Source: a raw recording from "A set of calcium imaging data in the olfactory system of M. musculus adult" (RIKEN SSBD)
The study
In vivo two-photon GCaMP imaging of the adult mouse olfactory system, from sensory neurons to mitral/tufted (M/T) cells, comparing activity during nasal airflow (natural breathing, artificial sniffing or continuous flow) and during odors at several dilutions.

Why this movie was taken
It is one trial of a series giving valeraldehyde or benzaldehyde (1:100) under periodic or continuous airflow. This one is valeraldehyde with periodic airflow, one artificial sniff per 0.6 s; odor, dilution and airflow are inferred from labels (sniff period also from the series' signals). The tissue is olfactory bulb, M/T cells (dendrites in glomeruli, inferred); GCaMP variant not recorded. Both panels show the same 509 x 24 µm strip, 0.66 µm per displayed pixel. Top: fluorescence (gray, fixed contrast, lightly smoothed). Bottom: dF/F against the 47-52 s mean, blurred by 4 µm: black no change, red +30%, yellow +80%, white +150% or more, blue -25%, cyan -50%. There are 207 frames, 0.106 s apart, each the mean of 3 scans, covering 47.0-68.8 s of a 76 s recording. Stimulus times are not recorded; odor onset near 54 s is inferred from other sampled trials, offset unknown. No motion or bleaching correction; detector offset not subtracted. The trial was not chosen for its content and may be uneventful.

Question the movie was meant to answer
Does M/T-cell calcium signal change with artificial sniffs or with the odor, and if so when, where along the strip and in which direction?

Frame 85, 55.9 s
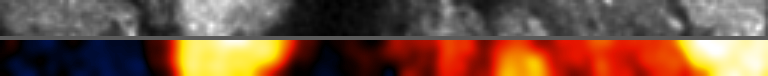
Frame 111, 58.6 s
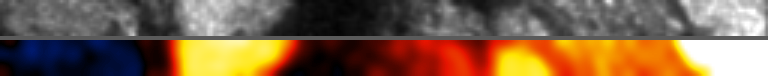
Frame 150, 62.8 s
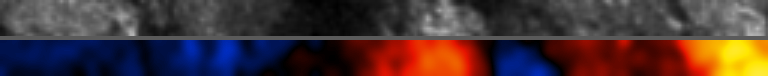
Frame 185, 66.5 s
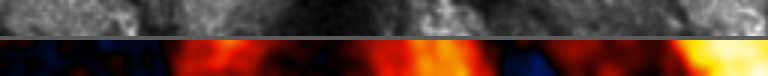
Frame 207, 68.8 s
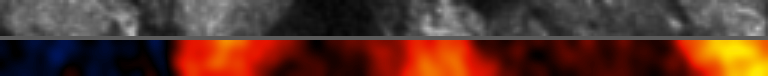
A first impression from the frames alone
Far-end glomerulus falls silent when the odor response ends, then regrows a sniff response about ten times its pre-odor size. The frames show the far end falling to about its mean by 61.4 s with one sniff skipped. It then regrows over successive sniffs: about +57% at 61.7 s, +109% at 62.2 s and +130% at 62.9 s, still +115% at 66.5 s and about +90% at 68.3 s. The same border limits the odor response and this after-response, so the same dendrites are probably involved. After-odor activity in mitral/tufted cells is known. A response that first vanishes, then builds sniff by sniff and needs sniff pulses (the notes report silence under continuous airflow and a repeat in a second trial) looks more like a changed gain for airflow than an odor tail. Possible causes are recovery from sensory or synaptic adaptation, release from inhibition, or raised mitral/tufted excitability that airflow input reveals. Residual odor re-released from the nasal lining by each sniff would also need sniff pulses, and is not fully excluded.

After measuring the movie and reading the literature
Smell-sensing patch pauses, then over-responds to clean sniffs
In two of two trials in one mouse, after a few seconds of valeraldehyde, one patch of olfactory bulb output-cell dendrites misses a sniff and then, within about three sniffs, responds to each further sniff with a swing nearly four times larger than before the odor, but leftover odor and a real change in sensitivity cannot be told apart here.

The test that would settle the cause, odor measured in the nose with blank trials and sensory-terminal imaging, cannot be run here. What follows is one region, two trials, probably one mouse.

Mitral/tufted-cell dendrites at the far end follow each artificial sniff weakly before odor and are strongly driven by valeraldehyde. When the odor ends, their signal falls to baseline in about a second. The next sniff produces nothing there, although other regions register it on time. The response then builds over three sniffs, 103, 204 and 249%, and declines slowly to about 170%. The second valeraldehyde trial repeats this. There the odor came two sniffs later and the pause and regrowth moved with it, so they follow odor offset and not the recording clock.

The first reader's 'ten times' compares peaks above a mean. The sniff-to-sniff swing rises 3.6-3.8 times, on a raised floor.

Could data handling have made it? Averaging three scans, projection to one strip and baseline choice act alike on all regions and both odors, so they cannot produce one region's regrowth. Motion is at most 0.25 px and the after-response is not clipped. Averaging does blur timing below 106 ms, though the fitted shift repeats in both trials. The excerpt stops before the response is over, so its full duration is unseen.

The effect is selective. Benzaldehyde drove the region to +312 and +259% but left no enlarged sniff response in 2 of 2 periodic trials. G2 paused and regrew about twofold after benzaldehyde in both. G3 and G4 ended below their pre-odor amplitude. Under continuous airflow (1 trial) the far region stayed at or just below baseline, but G2 stayed about 65% up, so needing pulses is not general.

A plain gain change should enlarge the response without moving it. Instead it rises 45-57 ms later than before odor and about 122 ms later than during odor; G2 shifts earlier. Weak lingering odor often gives late responses (established knowledge), and this is my leading inference at about 0.45. Against it: the far region's silence under continuous flow, unchanged timing as amplitude fades, no enlarged response in G3 and G4, and G2 swinging more after odor than during it in both trials. A circuit OFF response remains possible.

Among papers I opened, the nearest reports small post-odor inhalation transients, put down to incomplete clearance; offset-locked glomerular signals and decrement-sensitive cells are also known. The likely source and the afterimage paper could not be read. What may be new is only the skipped sniff followed by stepwise regrowth.

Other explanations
1) Pure gain increase for the same airflow (mechanosensory) input, about 0.15. For: in Far, absent under continuous air (1 of 1). Against: scaling should keep timing, but Far rises 45-57 ms later and G2 21-58 ms earlier in 2 of 2 trials, with a narrower Far pulse. Frames are 106 ms, and before-odor signal may mix several sources, so this disfavours but does not exclude it.
2) Circuit OFF response or release from inhibition without residual odor, about 0.3. For: region-specific; G2 pauses and regrows after benzaldehyde (amplitude 17-19 to 32-34 in 2 of 2). Against: no inhibition, terminal or blank data.
3) Raised excitability after any strong activity: unlikely alone. Benzaldehyde drove Far to +312% and +259% (swing 193 and 131) with no enlarged sniff response afterwards (amplitude 17.4 to 18.0, 15.5 to 12.7), though its mean stayed +31 to +37%. Valeraldehyde drive was larger, so a threshold is possible.
4) Missed sniff pulse: excluded, G0 and G2 peak during it.
5) Indicator decay, drift, focus, clipping or display scaling: excluded as main cause.
6) Valve leak after offset: same predictions as residual odor; not testable.

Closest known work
Nearest opened: PMC6597857 (passages read): artificial inhalation; small transients in clean-air inhalations just after odor, attributed to incomplete odor clearance. Same: sniff-driven after-odor signal, the main rival. Differs: small, no pause or build-up described in the passages.
PMC3578271 (passages read): offset-locked OFF calcium responses in juxtaglomerular cells and 2% of 91 responding glomerular regions. Same: offset locking. Differs: a transient, no sniff-by-sniff regrowth reported in the passages.
PMC6397952 (passages read): mitral/tufted cells respond to concentration decrements sniff by sniff. Differs: spikes, concentration steps.
PMC8059884 (passages read): prolonged glutamate signal with slow return after offset. Differs: not a regrowth.
PMC3610170 (passages read): apparent offset responses explained by sniff bursts; pacing is steady here.
PMC3761593 Patterson et al. 2013, 'odor afterimage': tried, not in the open collection, title only; probably the nearest of all.
PMC4585128 (abstract only): odor responses fall after prolonged odor; opposite direction.
Left as new, if anything: the skipped sniff followed by three-sniff regrowth of a later, narrower, nearly fourfold response in one glomerulus-like region.

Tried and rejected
Rejected: missed sniff, motion, duplicated frames, slow indicator decay, global brightness change; clipping of the after-response and dark-region background. Rejected: 'ten times' as a measure of sniff swing. Rejected: sniff pulses as a general need, because G2 stays about +65% under continuous airflow after valeraldehyde. Failed: subtracting G4 as background, since the baseline becomes near zero. Corrected: my first draft compared G2 single-harmonic amplitudes (46 vs 20) in trial 23; the full waveform gives 92 vs 47. Colour-panel values were only spot-checked.

